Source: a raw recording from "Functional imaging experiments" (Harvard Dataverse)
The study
Two-photon imaging of one mushroom body output neuron type per fly (MBON03, MBON04 or MBON22) in 27 tethered adult Drosophila on an air-supported ball, each over five 5-minute trials. Flies were single- or group-housed; some single-housed flies never received a second fly (inferred from file labels).

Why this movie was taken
It is the fifth trial, 2 h after epoch 3, of a single-housed female never given a second fly; her first trial is the control. MBON03 (MBON-beta'2mp) neurites express GCaMP6s and tdTomato. Three panels show one field: top, GCaMP6s (green, calcium); middle, GCaMP6s dF/F, black (0 or less) through purple and orange to pale yellow (1 or more), F0 being each pixel's 20th percentile in this movie; bottom, tdTomato (magenta, calcium-insensitive). Single plane, 0.311 µm/pixel, orientation unknown; 300 frames, 1.00 s apart, each the mean of 8 raw frames. No timed stimulus; walking not shown. Aligned on tdTomato, smoothed, exposed edges filled by reflection. Focal drift, deformation and bleaching are uncorrected, so changes shared with tdTomato may not be calcium. Contrast is set per movie. The authors excluded the first minute because of a possible effect of laser-scanning onset.

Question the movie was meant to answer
How, if at all, does calcium signal in MBON03 neurites vary over five minutes in a fly kept alone?

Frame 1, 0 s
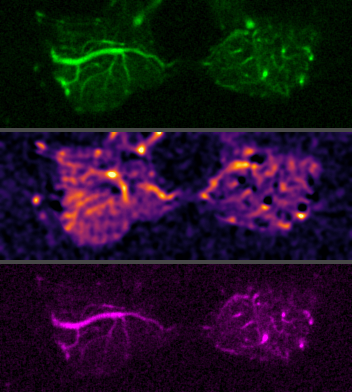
MBON03 is a glutamatergic mushroom body output neuron, known from other work to have dendrites in the β'2mp zone of the lobe on the side opposite its main neurite origin, in the contralateral compartment [PMC4273437]. There it collects cholinergic input from α'/β' Kenyon cells, at synapses tuned by dopamine neurons. Activating it together with related glutamatergic output neurons drives avoidance [PMC4416108], but lines restricted to fewer types, including one mainly for MBON03, gave no significant aversion [PMC4273436]. Here two arbors, probably the left and right MBON03 neurites, face each other across the midline. One shows a thick trunk giving off thinner branches into a rounded, finely textured field. The other appears as short segments and spots, so the plane probably cuts it at a different depth. GCaMP6s reports calcium entering with synaptic drive and spiking, while tdTomato marks the same neurites regardless of calcium. With no timed stimulus and no second fly, the movie probes how activity wanders by itself.

At the start, both arbors sit above their own low-end baseline, with moderate dF/F spread through the fine neurites and strongest beside the trunk. This could be spontaneous drive from Kenyon cells, a response to laser onset, or indicator that has not yet bleached; one frame cannot separate them. Paired bright and dark patches along the trunk and spots suggest displacement or focus differences from later frames, so the diffuse signal in the fine neurites is the better, though not independent, guide to calcium.

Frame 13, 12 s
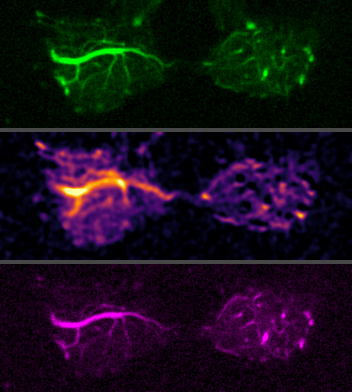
The MBON03 arbor with the thick trunk has a calcium transient just after recording starts, then relaxes. GCaMP6s in the fine neurites jumps within the first second and is highest at 2 to 3 s, while the trunk climbs to its peak at 3 s, about 37% above its starting signal, with dF/F at the top of the scale along much of its length. tdTomato in the trunk brightens by only about 15% over the same seconds, so calcium entry from Kenyon cell drive and spiking is the likelier cause, though a focus shift after 0 s may add to it. The opposite arbor makes a smaller rise of about 10% at 1 to 2 s, then declines, which could reflect weaker drive or its different depth.

By 12 s the fine neurites have fallen below their starting level, while the trunk has lost only a little and stays high, perhaps because thick processes clear calcium more slowly, or because the trunk is now better in focus. The tdTomato in both arbors is also easing down, so bleaching probably explains part of the decline. Laser onset is a plausible trigger, since three other trials of this same fly also show a high GCaMP6s signal in the first few seconds.

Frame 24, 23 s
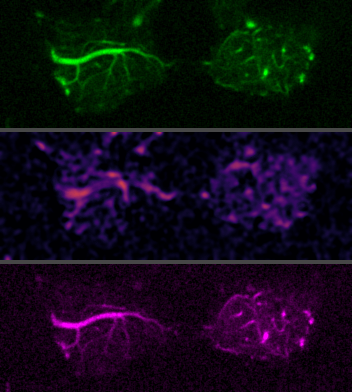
MBON03 on the trunk side keeps its calcium elevated for several more seconds, then quietens on both sides of the midline. After a small shared rise around 16 s, dF/F in the trunk, branches and fine neurites sags, then drops faster between 19 and 23 s, leaving the fine neurites near baseline and only patches of the trunk moderately raised. The opposite arbor is weaker but rises and falls at similar times. tdTomato in the trunk changes much less, so most of this is probably a real fall in calcium, as Kenyon cell drive or the neuron's own spiking wanes and GCaMP6s relaxes over seconds. The similar timing suggests input common to both sides, though shared motion could contribute.

Steady bleaching alone would not produce the rebound and then the quicker drop, which weakens that explanation for the earlier decline. Shifting patches at 18 to 19 s suggest some movement or focus change. A fading response to laser onset also remains possible.

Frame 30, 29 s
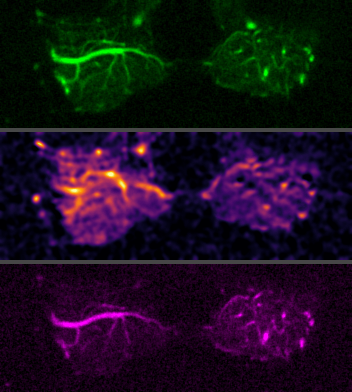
MBON03 drops almost to its resting calcium level by 25 s, then enters a new spontaneous rise, strongest on the trunk side. dF/F returns through its fine neurites and a branch beside the trunk at 26 s, builds to 28 s, then jumps at 29 s, when the lateral trunk brightens and the part of the field nearest the midline fills in. From 25 to 29 s GCaMP6s in the fine neurites rises by more than half, while tdTomato there rises by about 15%, much of which is probably GCaMP6s light leaking into the tdTomato channel. The broad rise is therefore mainly calcium entry. A plausible sequence is growing Kenyon cell drive onto the dendrites, then stronger depolarisation or spiking that engages the whole arbor.

The opposite arbor rises more modestly over the same seconds, again fitting partly shared input. Dark holes within it, new spots beside the trunk-side arbor, and a brief dimming of trunk tdTomato suggest a small focus shift or displacement from 26 s, so the trunk's apparent lag is uncertain. This rebound from near baseline makes a simple fading laser-onset response insufficient; ongoing network activity or the fly's unseen behaviour could drive it.

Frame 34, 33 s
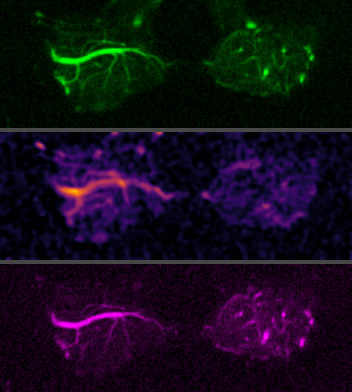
MBON03 brings its spontaneous calcium rise to a close, and the fine neurites recover before the thick trunk. On the trunk side, dF/F in the fine field is already easing at 30 s as the trunk fills into one continuous bright band. Over the next three seconds the fine field keeps falling, but is still about a quarter above its low-end level at 33 s, while the trunk comes down only modestly and stays clearly raised. tdTomato in the trunk stays nearly constant, so this is mostly a real fall in calcium, probably as Kenyon cell drive or spiking wanes. The gap in the trunk at 29 s, like the holes in the opposite arbor, closes by 30 s with little change in overall activity, so it was probably displacement.

The trunk also outlasted the fine neurites after the first transient. Its steady tdTomato now favours slower calcium clearance in a process with less membrane per volume, although continued spiking could also hold it up. The opposite arbor dims over the same seconds, again fitting partly shared input.

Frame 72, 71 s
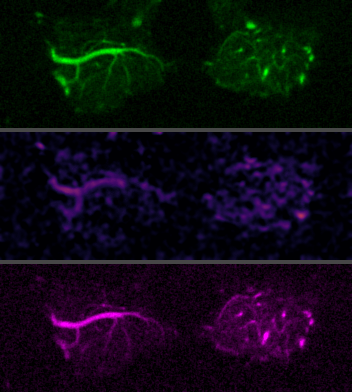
MBON03 on the trunk side passes through two modest calcium bouts, then sinks to a low level by 71 s. After a dip at 35 s, signal builds through the trunk and fine neurites to about 41 s, sags around 46 to 48 s and again at 55 s, then climbs to a second peak at 61 to 64 s, strongest along a continuous trunk. The fine neurites stay diffusely above baseline through most of the interval, perhaps on weak ongoing Kenyon cell drive, and reach their lowest level of this stretch at 71 s. Between 64 and 71 s the trunk loses about a fifth of its GCaMP6s while its tdTomato falls by about 7%, so most of that fall is probably calcium.

The opposite arbor rises with the first bout, but barely with the second, and has dimmed by 65 s, so the two sides match only part of the time. Tissue displacement probably explains the dark gaps and vivid segments that appear around 35 to 38 s and 46 to 55 s, when tdTomato in the trunk also dips. It may extend to the midline-directed branch and the spots outside the arbor.

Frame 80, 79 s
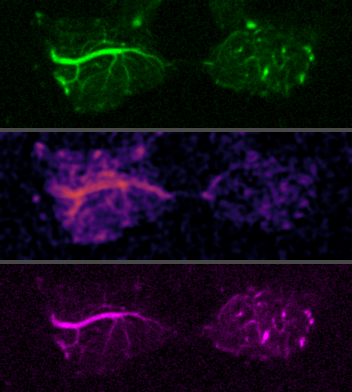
MBON03 on the trunk side reaches a deeper trough at 72 s, then begins another spontaneous calcium rise. By 74 s dF/F has returned in the lateral fine neurites and part of the trunk. It spreads through the rest of the fine field by 76 s, and the trunk and its branches strengthen to a continuous, moderately high signal by 79 s. GCaMP6s rises by about a third in both the trunk and the fine field, while tdTomato rises by only around a tenth, so most of this is probably calcium, perhaps growing Kenyon cell drive with added spiking. The climb over several seconds lacks the sudden jump seen at 29 s.

The opposite arbor rises at 75 s but sinks again by 78 s while the trunk side keeps building, which weakens the shared-input idea: each side probably has some drive of its own, although the planes differ. Two thin processes cross the midline, too dim to follow in single images but clear in tdTomato averaged over these seconds, and fainter in GCaMP6s. They are probably neurites linking the two sides, as expected for a neuron whose dendrites lie in the contralateral lobe [PMC4273437].

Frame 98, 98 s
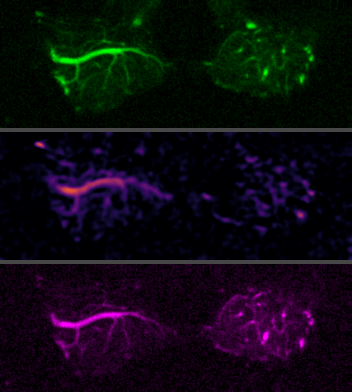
MBON03 on the trunk side falters, then completes a larger spontaneous calcium transient and quietens. Its fine neurites dip at 82 to 83 s and recover by 85 s. dF/F then climbs through the whole arbor to a peak around 91 s, strongest in the trunk and including the thin processes on both sides of it. By 98 s the fine field is close to baseline while the trunk stays moderately raised. tdTomato in the trunk changes far less, so most of this is probably calcium, perhaps Kenyon cell drive building in waves with added spiking before it wanes.

The trunk again outlasts the fine neurites, this time as a continuous band, which supports slower clearance in thick processes, though lingering spiking would look similar. The opposite arbor lifts by only about a tenth around the peak and falls back by 98 s, fitting shared drive that reaches this side weakly. The few spots and edge segments still raised there are probably displacement. The two thin processes that cross the midline persist in tdTomato averaged over the interval, although single images are too noisy to show them.

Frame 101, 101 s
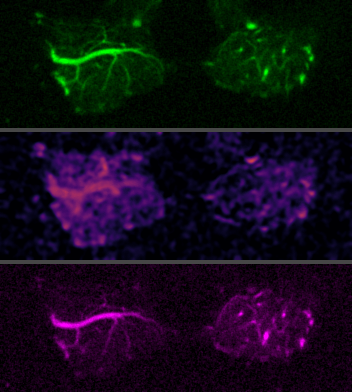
MBON03 begins another spontaneous calcium rise only seconds after quietening, and this time the fine neurites lead. On the trunk side, weak dF/F returns to the fine field at 99 to 100 s, then jumps at 101 s across nearly the whole arbor, including the thin processes on both sides of the trunk. The trunk's hottest stretch fades by 99 s, and at 101 s the trunk is broader but no hotter than at 98 s. tdTomato does not brighten to match in the fine field, so calcium entry is likely. A plausible sequence is fresh Kenyon cell drive reaching the thin dendrites while the trunk still clears calcium from the last transient, with strong spiking not yet evident.

The opposite arbor stays weak until 100 s, then rises modestly with the 101 s jump, again favouring partly shared input. A thin process beside the trunk also becomes clearer in tdTomato, so its bright dF/F may partly reflect focus.

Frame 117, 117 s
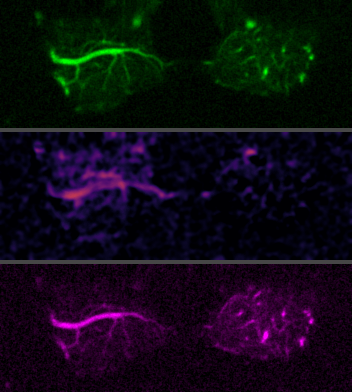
MBON03 on the trunk side carries the rise through to a full transient, then quietens over about 13 s. The fine neurites led at 101 s; by 103 to 104 s dF/F is strongest in the trunk, its branches and the process running toward the midline, fitting dendritic Kenyon cell drive followed by stronger depolarisation or spiking. The signal falls by 109 s and rebounds slightly from 110 to 113 s, perhaps a weak further bout of drive. By 117 s the fine field below the trunk is near baseline, while the trunk stays moderately raised with little change in tdTomato. That again fits slower clearance there, or lingering spiking.

The opposite arbor brightens modestly with the transient, holds some of that signal until about 111 s, then declines to near baseline by 117 s, so it follows the trunk side with a much smaller swing. A process beside the trunk and the midline-directed tip are clearer in tdTomato by 117 s, so focus probably contributes to their persistence. Averaged over the interval, tdTomato shows that two thin neurites span the gap between the tip and the facing stub.

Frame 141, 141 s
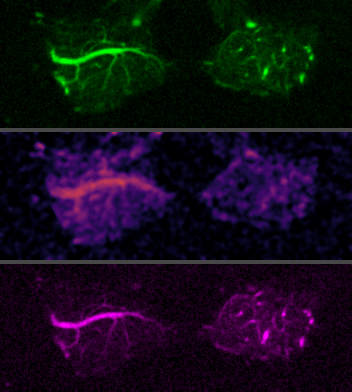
MBON03 on the trunk side falls into its deepest quiet period so far, then restarts in two bouts. By 121 s the trunk has lost much of its excess signal, and from 124 s both trunk and fine neurites sit at or below F0, staying there until about 131 s apart from a faint midline-directed branch. tdTomato stays nearly constant, so calcium probably dropped as Kenyon cell drive or spiking paused. Inhibition is possible but untested; MBON03 is known to receive synapses from the inhibitory output neuron MBON11 [PMC7909955]. The later recovery argues against bleaching. The trunk's clearance within about 8 s shows its persistence at 117 s was mostly transient, rather than a fixed focus offset.

Weak signal returns diffusely to the fine neurites at 133 s and jumps across the whole arbor at 134 s, with the trunk peaking a second later. The fine field then fades by 136 to 137 s while the trunk lingers, so this was a short, complete bout. A second rise builds from 138 s and fills the arbor by 141 s. Dendritic input followed by stronger depolarisation or spiking would fit both. The opposite arbor, near baseline during the lull, brightens modestly in both bouts, again favouring partly shared input.

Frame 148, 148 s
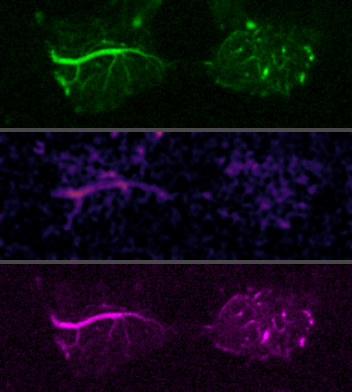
MBON03 on the trunk side quickly completes the calcium transient that was building at 141 s, then quietens from the fine neurites inward. dF/F peaks at 142 s, when the trunk and a thin process alongside it brighten most, fitting stronger depolarisation or spiking on top of Kenyon cell drive. The fine field below the trunk weakens by 145 s and is close to baseline at 146 to 147 s, while the trunk stays high until 146 s and falls over the next two seconds. tdTomato in the trunk stays nearly constant, so most of this is probably a real calcium fall.

The same order again fits slower clearance in thick processes. However, weak signal also lingers at 148 s in a side branch and in thin neurites above the trunk, so calibre alone may not explain it; local input or a slight focus change could contribute. The opposite arbor makes no sharp peak, and its patchiness at 142 s is probably displacement, but it holds a modest diffuse rise through 145 s and then dims with the fine field across the midline. The two sides therefore seem to share timing here, with a much smaller swing on this side.

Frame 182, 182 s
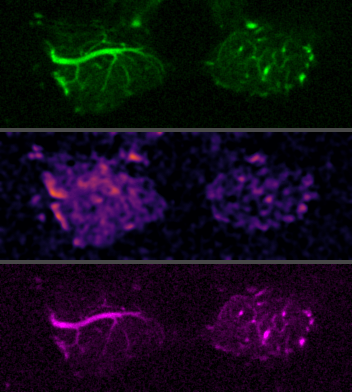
MBON03 on the trunk side lingers at a weak, patchy calcium level until about 156 s, falls silent, then goes through two spontaneous rises separated by a trough. From 159 to 162 s its fine neurites and nearly all of the trunk sit at or below F0 while tdTomato holds fairly steady, so the tonic Kenyon cell drive or spiking that normally lifts the arbor has probably paused; inhibition is also possible. At 164 to 165 s calcium returns evenly through the fine field without a distinct trunk signal. The fine field peaks at 166 s and the trunk at about 169 s; by 171 s the trunk stands out as the field wanes, and by 176 s little remains of either. This again fits dendritic input first and a slower response in the thick process.

At 182 s a stronger rise fills the fine neurites, with little change in tdTomato. The hot lateral edge segments were already raised in the trough before it and also brighten in tdTomato, so displacement probably adds to them. A focus change also probably explains the lost midline-directed tip and the newly clear branch above the trunk.

The opposite arbor stays weakly active during the silence and then drifts slightly down, rather than up, while the trunk side rises at 165 to 169 s. It joins the rise at 182 s. That is good evidence for side-specific drive alongside some shared input.

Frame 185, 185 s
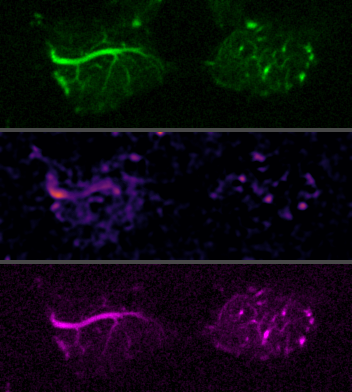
MBON03 on the trunk side lets its calcium rise collapse within about three seconds, without the strong trunk peak that crowned several earlier transients. The fine neurites weaken at each step from 182 s, and by 185 s they keep only faint, patchy dF/F. The trunk stands out mainly because the field around it fades, not because it brightens. This would fit a short bout of Kenyon cell drive with little added spiking, followed by faster clearance from the thin dendrites. tdTomato in the trunk stays nearly constant, so much of the fall is probably calcium.

The lateral bend of the trunk hardly declines, whereas the edge segment below it fades, returns and fades again between successive seconds. That flicker supports displacement there and makes the bend an unreliable measure of lingering calcium.

The opposite arbor loses its diffuse signal over the same seconds, leaving scattered spots, so this decline again suggests partly shared loss of drive.

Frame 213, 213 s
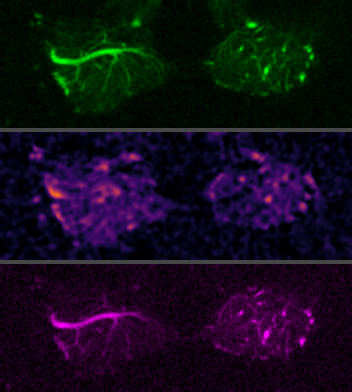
MBON03 on the trunk side slides into near-complete silence by 194 s, then produces two separate spontaneous calcium rises. From about 201 s dF/F returns to the fine neurites and trunk, filling both by 204 s; it has collapsed by 208 s, then returns through the fine field by 213 s. tdTomato rises far less than GCaMP6s in both, so these are probably brief bouts of Kenyon cell drive separated by pauses. At 213 s most of the trunk does not stand out, which would fit dendritic input with little added spiking, though the patchy signal hints at displacement. Faint dF/F outside the arbors means some of this rise may be out-of-focus or background light.

The opposite arbor also brightens at 204 and 213 s and dims at 208 s, the clearest recent support for partly shared input. The lateral bend faded by 194 s but stays bright at 208 s, again making it a poor calcium gauge. Averaged over the interval, tdTomato shows two thin processes crossing the midline, one much dimmer than the other. Because this marker is insensitive to calcium, they are probably true neurites joining the two sides, as expected from MBON03's contralateral dendrites.

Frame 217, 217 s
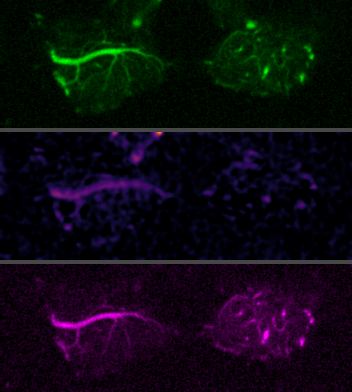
MBON03 on the trunk side lets its latest calcium rise decay over about four seconds, again from the fine neurites inward. Diffuse dF/F in the fine field weakens from 213 s, is patchy by 216 s and is nearly gone at 217 s. The trunk becomes a more continuous band by 215 to 216 s, then begins to dim, but remains modestly raised along its length. This would fit fading Kenyon cell drive followed by slower clearance in the thick process, perhaps with some late spiking. tdTomato in the trunk stays nearly constant, supporting a real calcium fall, although small displacement probably explains part of the change from patches to an even band.

The midline-directed tip reappears in both indicators at 217 s, so focus probably contributes to its dF/F. The dim processes crossing the midline cannot be traced continuously at 217 s alone, but both stand out in tdTomato when these seconds are averaged, so the link between the sides persists.

The opposite arbor loses its diffuse signal over the same seconds and keeps only scattered spots, again suggesting partly shared loss of drive.

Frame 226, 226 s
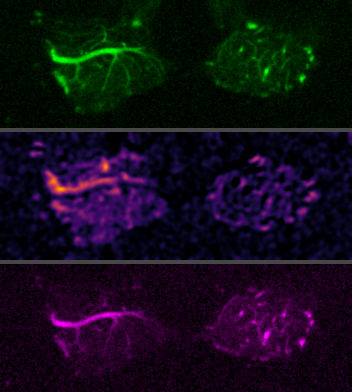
MBON03 on the trunk side dips without falling fully silent, then gradually builds a new spontaneous calcium rise. At 218 to 220 s the fine neurites are close to baseline, but the trunk keeps about a tenth more GCaMP6s than its low-end level and looks patchy. At 221 s weak dF/F returns diffusely through the fine neurites with no distinct trunk, and it hovers there through 223 s. From 224 s the trunk strengthens modestly, and at 226 s the fine field also rises. This again fits Kenyon cell drive reaching the dendrites first, followed by wider depolarisation or spiking, though spikes are not resolved here.

The vivid band along the trunk at 226 s is not matched by a jump in its total GCaMP6s, which is flat from 224 s, so displacement probably makes that step look sharp. The branch above the trunk is clearer in tdTomato and the midline-directed tip has gone, so focus also exaggerates local changes, including the lateral bend that stayed bright at 220 s.

The opposite arbor stays near baseline at 218 to 220 s, flickers up weakly around 222 s and rises modestly at 226 s, as if the two sides share mainly the stronger drive. Dark holes there point to some displacement too.

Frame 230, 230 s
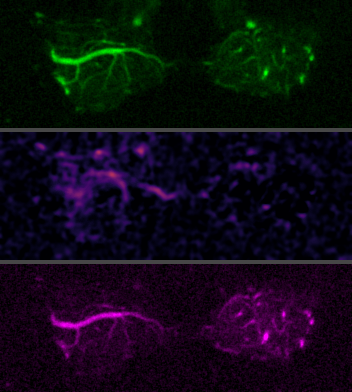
MBON03 on the trunk side relaxes partway from its calcium rise over about four seconds, and the fine neurites again fade before the trunk. They hold their signal through 227 s, weaken at 228 s and keep only about a tenth above baseline at 229 to 230 s. The trunk is an even band at 228 s, then weakens step by step, but at 230 s its GCaMP6s is still about a quarter above its low-end level. tdTomato in the trunk stays within several percent over these last seconds, so the fall is probably waning Kenyon cell drive or spiking, with calcium clearing more slowly from the thick process, while some activity continues.

The trunk band breaks up at 227 s while the fine neurites stay active and trunk tdTomato dips, then returns at 228 s, which is displacement or focus more than calcium.

At 230 s the arched branch and midline-directed process stand out; the latter is also clearer in tdTomato, so focus probably contributes. The two thin processes spanning the midline remain present in tdTomato averaged over these seconds.

The opposite arbor dims from 228 s, fitting partly shared loss of drive.

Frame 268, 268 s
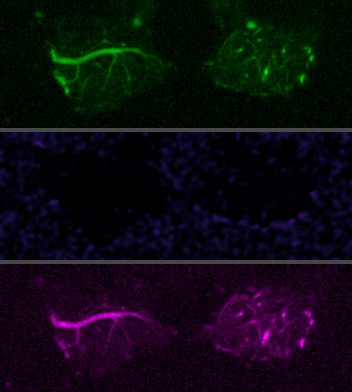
MBON03 on the trunk side carries on through one more modest, uneven calcium bout lasting about ten seconds, then both arbors enter the most complete shared quiet period so far. From 232 s dF/F hovers through the fine neurites and trunk, and it is fullest at 239 to 241 s. It breaks down within about two seconds, so by 243 s only a weak patchy field remains, apart from the lateral bend and edge segments, whose persistence is probably partly displacement. By 247 s the trunk-side arbor is at or below F0 and, apart from a faint flicker at 252 s, it stays there at every second to 268 s. Its raw GCaMP6s keeps sinking slowly, while trunk tdTomato holds nearly constant from 249 s, so calcium probably kept falling as tonic Kenyon cell drive or spiking ceased. Inhibition, for example from MBON11, which is known to synapse onto MBON03 [PMC7909955], or a change in the fly's unseen behaviour could also be responsible.

The opposite arbor dims over the same seconds, is nearly empty by 249 s and silent at 255 s, then shows only faint spots and a lower rim, probably displacement. Unlike the one-sided lull at 159 s, this favours shared loss of input. Bleaching may deepen the sub-baseline level, but the abrupt drop argues against it alone.

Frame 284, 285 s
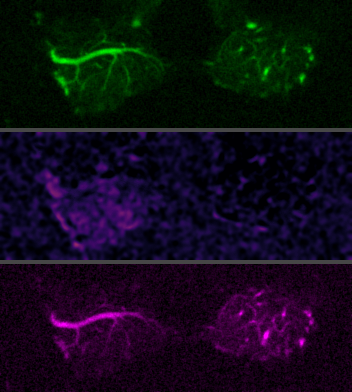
MBON03 on the trunk side stays silent through 281 s, then restarts abruptly in only part of its arbor. During the lull its GCaMP6s keeps sliding, losing about a tenth more while tdTomato changes less and the opposite arbor stays level, so this side is still losing calcium after both sides went quiet. The pause lasted about 35 s, the longest seen here. Within about one second, by 283 s, GCaMP6s in the fine neurites below the trunk rises by half, while the neurites above the trunk stay dark and most of the trunk only begins to recover. The trunk catches up by 284 s, and by 285 s the region above it has partly recovered. tdTomato changes by less than a tenth, so this is calcium entry, probably renewed Kenyon cell drive onto one part of the dendritic field that then spreads; local release from inhibition could look the same. The sudden recovery makes bleaching an unlikely main cause of the silence.

The opposite arbor shows only faint scattered signal and its lower rim, so this restart is largely one-sided. Shared quiet therefore need not mean one common source of drive. The lateral bend and edge segments are again hottest, probably partly displacement, and slightly raised background may add to the diffuse signal.

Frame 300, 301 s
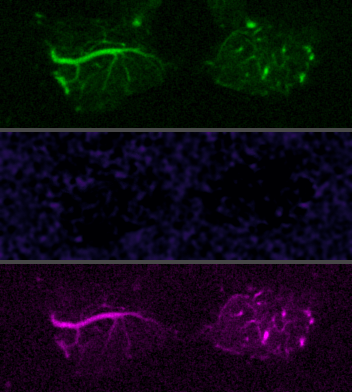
MBON03 on the trunk side loses its restart by 288 s, produces two small calcium rises at about 293 and 296 to 299 s, then falls silent by 301 s. At 293 s dF/F fills the trunk and fine neurites together, then fades by 295 s; a second, dimmer signal fills both until about 298 s. At 300 s the fine field has emptied while the trunk is still a visible band, and a second later the trunk has gone too. tdTomato in the trunk stays nearly constant, so these are probably short bouts of Kenyon cell drive, perhaps with some spiking. The last fade again runs from fine neurites to trunk, as slower clearance in a thick process would predict.

The uneven signal at 290 s, in the branch above the trunk and the midline-directed processes of both sides, probably owes much to displacement. The opposite arbor rises by only about a tenth around 290 s and more faintly at 296 to 297 s, and ends near its lowest level, so it follows weakly.

At 301 s even the lateral bend and edge segments have dimmed. Across five minutes alone, MBON03 calcium waxes and wanes in bouts lasting seconds, with the longest lull and weaker bouts late, which bleaching may exaggerate. What drives them remains unknown.

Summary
MBON03 dendrites are known from other work to collect α'/β' Kenyon cell input in the β'2mp zone. Activating MBON03 together with related glutamatergic output neurons drives avoidance [PMC4416108], though lines restricted to fewer types gave no significant aversion [PMC4273436]. Here the arbor with the thick trunk produced repeated spontaneous calcium bouts, each rising and falling over seconds. The strongest came at 2–4 s; others peaked near 30, 91, 103 and 142 s, with smaller ones near 41, 64, 80, 135, 169, 182, 205, 213–215, 225–228, 240, 284 and 293 s. Between bouts it often fell to baseline or below, notably at 124–131, 159–162 and 194–199 s. Its longest lull ran from about 247 to 281 s, with GCaMP6s sinking throughout, and it was silent again at 301 s. Trunk tdTomato fades slowly by about a fifth and rises slightly with each bout, probably because GCaMP6s light leaks into it, but the bouts are several times larger in GCaMP6s, so most are calcium. Waxing Kenyon cell drive with added spiking is a plausible cause, but neither was measured. The opposite arbor usually followed with a smaller swing. Vivid isolated spots, edge segments and dark holes were probably displacement or focus.

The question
The movie answers it partly. In this fly, MBON03 calcium is not steady: even after the excluded first minute it fluctuates in irregular bouts, shown by the low field at 71 s, the full arbor at 141 s, the fading one at 217 s and the empty one at 301 s. Bouts are weaker after about 241 s and the longest lull is late, but bleaching may exaggerate that decline, and in the same fly's first trial a long quiet period was followed by full-sized bouts. The recoveries at 134 and 283 s show that bleaching does not explain the lulls. High signal at the start recurs in three other trials of this fly, so an onset response is plausible there. The cause of the bouts is unresolved, because walking is not shown. One fly without a group-housed comparison cannot show that isolation produces this pattern.

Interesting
1. The trunk follows the fine neurites by about a second on average, in rises as well as falls (clear fades at 98, 148, 217, 229 and 300 s). Dendritic input first, then a thick process that fills and clears slowly, would fit; spiking that starts and ends later would too. Confidence is moderate, since the lag equals the frame interval. Faster volumetric imaging with voltage recording could separate these, with decay measured against calibre.

2. After the longest lull the arbor restarted within a second at 283 s in the neurites below the trunk, while those above it and the opposite arbor stayed quiet. More generally the two sides are correlated but unequal: the opposite arbor moves about a third as much, and drifts down during the rise at 165–169 s. This could mean shared input plus drive or inhibition specific to a side or sub-region. Confidence is moderate for the local restart and low to moderate for the side difference, because the planes differ and the sides were more tightly correlated in three earlier trials. Matched volumes of both sides would test it.

3. Two thin processes cross the midline in averaged tdTomato and GCaMP6s throughout the movie, too dim to follow in single images. They are probably labelled neurites joining the two sides, as expected from MBON03's contralateral dendrites and bilateral axon [PMC4273437]. Confidence is high that they exist and low about which neuron or part they are. Single-cell labelling or connectome matching would test it.

